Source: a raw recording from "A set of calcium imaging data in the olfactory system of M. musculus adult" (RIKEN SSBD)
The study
The authors use in vivo two-photon GCaMP imaging at several levels of the adult mouse olfactory system (sensory neurons, their axon terminals in glomeruli, mitral/tufted cells) to compare activity during nasal airflow and during odors at several dilutions.

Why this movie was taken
It is one trial of a concentration series with amyl acetate, ethyl hexanoate and no-odor blanks. A tracheotomized mouse receives artificial sniffing, one cycle per 0.6 s (inferred). GCaMP3 (brighter when calcium rises) is in mitral/tufted cells, probably dendrites in glomeruli (inferred). Odor: amyl acetate 1:300 (inferred from the file label). Stimulus times are not recorded; onset near 55 s is inferred from sampled trials of the series. Both panels show the same 501 x 24 µm strip. Top: fluorescence in gray. Bottom: dF/F against the 48-53 s mean; black no change, red +30%, yellow +80%, white +150% or more, blue -25%, cyan -50%; 4 µm blur, detector offset not subtracted. 198 frames, 0.111 s apart, each the mean of 3 scans, cover 48.0-69.8 s of a 73 s recording. No motion or bleaching correction, so drift can mimic change.

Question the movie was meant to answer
Does mitral/tufted cell fluorescence change during the odor trial, and if so where along the strip, when, in which direction, and in step with the sniff cycle or not?

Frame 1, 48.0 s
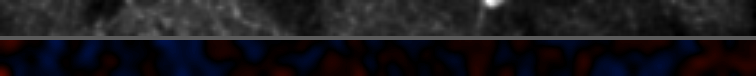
Mitral and tufted cells are the output neurons of the olfactory bulb. Each typically sends one apical dendrite into a single glomerulus, where its tuft receives glutamate from the axons of sensory neurons sharing one odorant receptor. Excitation admits calcium, which GCaMP3 reports as brighter fluorescence, while periglomerular and granule interneurons can hold activity down. Other work shows that airflow alone can drive many sensory neurons, which are mechanosensitive, so each artificial sniff may carry an input even without odor. Amyl acetate, expected near 55 s, will test whether odor adds to, suppresses or retimes that drive. About five frames cover each 0.6 s sniff, but GCaMP3's slow decay will blunt any rhythm.

For now the cells are in their pre-odor state, with air presumably cycling through the nose. Finely textured, moderately fluorescent neuropil, probably dendritic tufts, alternates with dim gaps that could be vessels or weakly labelled tissue between glomeruli. One very bright compact body with a thin process is perhaps a labelled soma; its brightness may reflect heavy expression rather than firing. The weak rises and falls in dF/F form a patchwork that does not follow these territories, so they look like noise around baseline, and one frame cannot reveal sniff locking.

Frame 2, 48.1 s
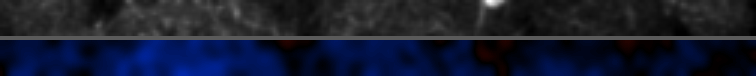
Fluorescence in the mitral/tufted neuropil falls almost everywhere at once, but by graded amounts. The patchwork of the first frame gives way to a broad dip below baseline, deepest in the textured neuropil patch toward one end of the strip (about 10% down), about 6% in the middle neuropil, only 2-3% toward the other end, and weak or absent around the bright soma-like body and its process. Such a shared dip is unlike the independent pixel noise I described before.

One possibility is that the tufts are between airflow-driven inputs, so calcium entry has paused in several glomeruli together, perhaps helped by inhibition from interneurons. A fall of this size in 0.1 s is quick but possible: GCaMP3 releases calcium with a half-time of about 130 ms at 37 °C in vitro (PMC4630588), and the neuropil may have been falling already. A slight shift of the brain in depth with pulse or breathing could also dim the tissue abruptly. A sniff-driven trough should return about every 0.6 s and be strongest in the same neuropil; one dip cannot decide. Odor is not expected yet.

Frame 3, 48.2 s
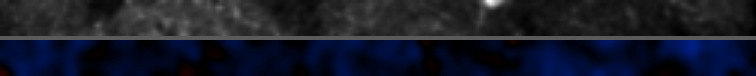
The neuropil patch that dipped deepest recovers to near baseline within one frame, while the tufts beyond the bright soma-like body, toward the other end of the strip, now sit lowest, about 5-7% down. Mitral/tufted fluorescence is therefore still slightly below baseline in most places, but the minimum has moved.

If this is calcium, the first patch may have received its next airflow-driven input before its neighbours did; in other work, sensory terminals and mitral/tufted cells fire at different phases of the sniff (PMC7378796). A rise in 0.1 s is plausible for GCaMP3 after a burst of input. A brief tilt or depth shift of the brain could also produce a drop and rebound, although the fine texture hardly moves sideways, and noise contributes at this size. A repeat of the same spatial order about 0.6 s later would favour sniff-locked drive, although movement tied to breathing could also recur.

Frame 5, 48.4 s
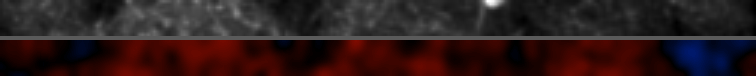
Mitral/tufted tufts now brighten patch by patch, as expected if separate glomeruli receive airflow-driven input at slightly different times. The textured patch that recovered first leads, reaching about 10% above baseline by 48.3 s, with edges that closely follow its neuropil. About 0.1 s later it is still raised, and the middle neuropil and the tufts just beyond the bright soma-like body have joined it at about 7-8%. The patch at the far end stays roughly 5-10% below baseline throughout.

This order strengthens the phase-difference reading: sensory axons probably release glutamate earlier in the leading glomerulus, and calcium then enters its postsynaptic dendrites. The far patch may be driven later in the sniff, or be held down by interneurons. A pure depth shift explains these staggered territories less well, and the tissue texture stays in place as they brighten, but a small tilt could still contribute. Odor is not expected yet, so the next cycle should test this order.

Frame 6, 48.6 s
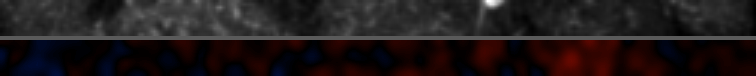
The mitral/tufted tufts that brightened first are now the first to fade. The leading textured patch drops from about 9% above baseline to near zero in one frame, and the middle neuropil falls most of the way too. Tufts beyond the bright soma-like body stay raised at about 6%, up to 10-14% in one patch, while the far patch climbs out of its dip to about baseline.

If this is calcium, each glomerulus is passing through its own phase of an airflow-driven cycle, with inputs ending early in the leading patch and starting late at the far end. A fall of this size is within reach of GCaMP3, given its half-time of about 130 ms at body temperature. The sequence from the leading patch to the far end resembles what a rocking tissue surface would give, but the end neuropil on the leading patch's other side fades together with it, which a simple rocking motion explains poorly. The texture also moves sideways by only about 0.1-0.2 µm, though depth is not measured. A dip like that at 48.1 s, returning near 48.7 s, would show a rhythm at the sniff period but not its cause.

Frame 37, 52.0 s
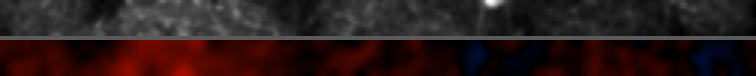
Mitral/tufted fluorescence keeps cycling around its pre-odor baseline, with no lasting rise or suppression. In the latest cycle, the leading textured neuropil goes from about 10% above baseline to 12% below it at 51.8 s, then is raised again by 52.0 s. The swing repeats every 0.60 s with little variation in size, so noise cannot explain it and a metronomic drive such as the artificial sniff is the natural source.

The end neuropil peaks with the leading patch, the middle about 0.05 s later, the tufts beyond the bright soma-like body slightly later again, and the far patch about 0.25 s later, nearly opposite. The far patch reaches about 12% while the others fall, so it is not simply held down, as I suggested at 48.4 s; its pulses vary in size. Each cycle in the leading patch rises in about 0.2 s and falls over about 0.35 s, the asymmetry expected of GCaMP3 rather than of a rocking brain, and the texture moves sideways by less than 0.1 µm in step with it. In a no-odor trial from the same mouse the leading patch swings just as far while the middle barely cycles, as separate glomerular drives would allow and a rigid tilt would not. A small depth component remains possible. An odor response must appear as a change in level, size or timing.

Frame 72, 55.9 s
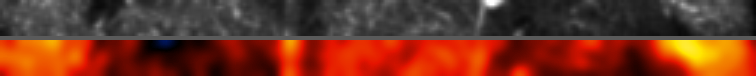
Amyl acetate has probably reached the nose, and mitral/tufted dendrites in selected glomeruli now take up far more calcium than airflow alone produced. The small sniff-period swings continue unchanged until about 54.7 s. The middle neuropil then jumps to 25% by 54.9 s and climbs to about 85% at 55.4 s. The far patch follows about 0.1 s behind, reaching 55% at 55.1 s and almost 90% near 55.6 s, while neuropil at the opposite end climbs to about 45% by 55.3-55.9 s. The leading patch only drifts to about 5-10% above baseline, but its regular swing of about 10% to either side has flattened, so the odor does reach this glomerulus's circuit.

The increases stop at glomerulus-like borders, greatly exceed the earlier swings and are absent from a no-odor trial of the same mouse, so tilt cannot explain them. The thin process beside the bright soma-like body and a narrow strip between the leading and middle patches also brighten by about 40%, so labelled processes outside the main tufts respond. The middle neuropil's fall to roughly 35% by 55.9 s is plausible GCaMP3 decay. The weaker tufts between the far patch and the bright soma-like body stay about 5% below baseline until 55.4 s, then reach about 20% as the middle fades, from later input or after passing inhibition. Further sniffs must show whether this order repeats.

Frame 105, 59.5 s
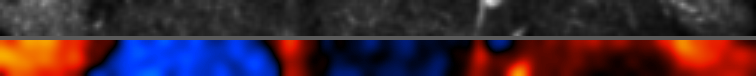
Over these seconds, odor activity becomes more divided between glomeruli, with some mitral/tufted dendrites still excited and others suppressed. From about 56.3 s the leading patch sinks below its pre-odor level, reaching about 20% down by 58 s and staying there with only a small residual pulse. The odor therefore acts on this glomerulus by suppressing it. Interneurons driven by active glomeruli may be inhibiting these dendrites, or the odor may be reducing their airflow-driven sensory input; GCaMP3 cannot separate these, although in other work suppressed mitral/tufted cells nearly always showed reduced glutamate input too (PMC8059884). The loss follows the patch's borders while its neighbours stay raised, the texture shifts sideways by only 0.1-0.2 µm, and the same loss appears in other odor trials but not in a no-odor trial of this mouse, so it is not focus.

The middle neuropil has returned to near baseline by about 57 s, pulsing weakly between about -4% and 12%, as its input adapts or as inhibition builds. The end neuropil peaked near 60% at 56.6 s and is easing toward 40%. The far patch still pulses, from about 30% to 50% near 59.3 s and back. It peaks about 0.2 s after the middle neuropil's small rise, repeating the earlier order and supporting sniff-locked timing. The weaker tufts beside it also pulse once per sniff, having reached about 30% near 56.3 s.

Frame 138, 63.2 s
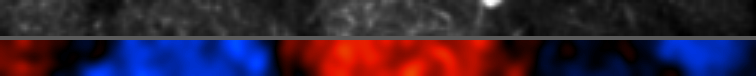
Mitral/tufted activity has redistributed between glomeruli, probably because amyl acetate has ended. The far patch peaks at about 40% near 60.5 s, misses its next pulse and falls through baseline at about 61.3 s, settling 16% below it with almost no cycle. The leading patch regains a sniff-sized pulse from about 61.5 s while its mean stays low. From about 62.0 s the middle neuropil, near baseline at 59.5 s, is strongly driven once per sniff, peaking at 42% and then 62% above baseline; in the latest cycle its dendrites rise from 16% to 62% and fall back to 27%, each in about 0.3 s. The end neuropil has decayed to within about 10% of baseline.

Stimulus times are unrecorded, but activity in the other trials of this mouse, including ethyl hexanoate, also turns over at 61-62 s, which fits a shared odor offset. The far patch is then losing odor drive and entering after-suppression, and the middle tufts rebound once the odor stops. In other work, mitral/tufted glomeruli quiet during an odor can respond after it ends, possibly by release from inhibition (PMC13066794); recovery of overdriven sensory neurons is another possibility. The middle patch's return makes simple adaptation, suggested at 59.5 s, doubtful. Fine texture stays recognisable in both patches, including the dimmed far fibres, and the same pair of changes recurs at two other amyl acetate dilutions, so focal drift is an unlikely cause.

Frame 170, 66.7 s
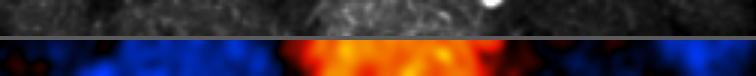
Mitral/tufted dendrites outside the middle neuropil are partly returning to airflow-driven cycling, while the middle glomerulus becomes still more active. Its pulses have built over successive sniffs, and its dendrites now swing from roughly 50% to 85-90% above baseline, against about 27-73% near 63.3 s. The swing is similar but the floor is higher, suggesting calcium that does not clear between sniffs, from rebound, lingering odor or weaker inhibition. The same build-up occurs at two other amyl acetate dilutions but not in a no-odor trial, so focal drift does not explain it.

The leading patch no longer stays low all cycle. It climbs from about 17% below baseline to slightly above it at 66.4 s, then falls back, so its suppression is easing. The end neuropil now swings around baseline, its odor excitation gone, but it peaks almost 0.1 s ahead of the leading patch, whereas the two rose together before the odor. Weak tufts beyond the bright soma-like body still peak about 0.1 s after the leading patch, close to the pre-odor order.

The far patch remains about 16% down with almost no pulse. Its fibres keep their pattern, so persistent suppression or loss of its airflow drive is likelier than lost focus.

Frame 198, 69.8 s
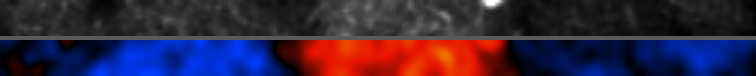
The middle glomerulus is still driven once per sniff at the end of the movie, but less strongly than near 66.7 s. Its dendrites rise from about 42% to 80% above baseline by 69.5 s, then fall to roughly 33% over 0.3 s. The raised floor I linked to uncleared calcium is therefore declining, as a rebound or lingering odor input would when it fades.

The leading patch again completes a cycle, from about 6% above baseline at 69.4 s to 20% below at 69.8 s. This swing is close to its pre-odor size around a mean about 8% lower, suggesting that airflow drive has returned with some suppression remaining. Weak tufts beyond the bright soma-like body peak about 0.1 s later, so that part of the phase order survives the odor, while the end neuropil still peaks about 0.1 s earlier than the leading patch instead of with it. The far patch has crept up to about 10-13% down and still barely pulses. Overall, amyl acetate probably changed activity levels between glomeruli more than their timing.

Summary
Mitral and tufted cells receive sensory input through dendritic tufts in glomeruli, while interneurons can restrain them; GCaMP3 reports the resulting calcium. From 48 to 54.7 s, neuropil patches cycled by about 4-12% either side of baseline every 0.60 s, with different phases along the strip. Airflow-driven input is the likeliest cause: the period is fixed, rises are faster than falls, and the texture moves sideways by less than about 0.1 µm in step with the cycle. A small depth movement is not excluded.

From about 54.8 s, presumably as amyl acetate arrived, the middle glomerulus brightened abruptly, peaking near 85% at 55.4 s. The far patch reached almost 90% at 55.6 s and the end neuropil about 60% by 56.6 s. The middle then fell to near baseline by about 57 s, while the far patch kept pulsing and the leading patch sank to about 20% below baseline by 58 s.

The far patch stopped pulsing after 60.5 s and fell below baseline at 61.3 s. From about 62 s the middle dendrites rose again, building over 2-3 s into pulses between about 50% and 88% once per sniff that outlasted the movie, though weakening. The leading patch resumed cycling from about 61.5 s, around a lower mean that slowly recovered.

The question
Yes, fluorescence changes, and differently in each patch. The middle glomerulus rises from 54.8 to about 57 s and again from about 62 s; the far and end patches rise early, then fall, the far patch to 16% below baseline; the leading patch is suppressed from about 57 s. Every main patch is modulated at 0.60 s, before, during or after the odor, on top of these slower changes, so activity is in step with the inferred sniff period. Two other amyl acetate trials (1:100 and 1:2700) repeat the pattern with similar sizes and turnover times. A no-odor blank shows the cycling but only slow shifts of about 5-15% in the leading and far patches from 55 to 61.6 s, so switching the air stream may itself have a small effect. These trials place odor near 55-61 s and argue against focal drift, which was under 1 µm sideways. True locking to airflow remains unproven without that trace.

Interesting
1. The middle glomerulus responds in two phases separated by about 5 s near baseline. The second begins about 1 s after the far patch loses its odor pulses and recurs at all three amyl acetate dilutions examined, so a response after odor offset is likely. Its cause is open: release from inhibition, recovery of overdriven sensory neurons, or lingering odor. Record odor concentration with a photoionization detector, vary odor duration, and image sensory terminals alongside mitral/tufted dendrites.

2. The far patch changes from excited to about 16% below baseline and loses most of its pulse, just before the middle becomes active. The same happens after amyl acetate and ethyl hexanoate but not in the blank, so confidence in a real loss of calcium is good; lateral inhibition, after-inhibition or loss of sensory drive could cause it. Image sensory terminals in the same patch, then block GABA receptors locally.

3. The leading patch's cycle returns at a similar size around a lower mean, still about 0.1 s before the weaker tufts, but the end neuropil now peaks almost 0.1 s ahead of it instead of with it. Odor may therefore shift level more than phase, with confidence moderate because frames are 0.11 s apart and the end-neuropil shift is clear in only one of the two other amyl acetate trials. Image faster with airflow recorded, and compare trials with airflow paused while breathing continues.

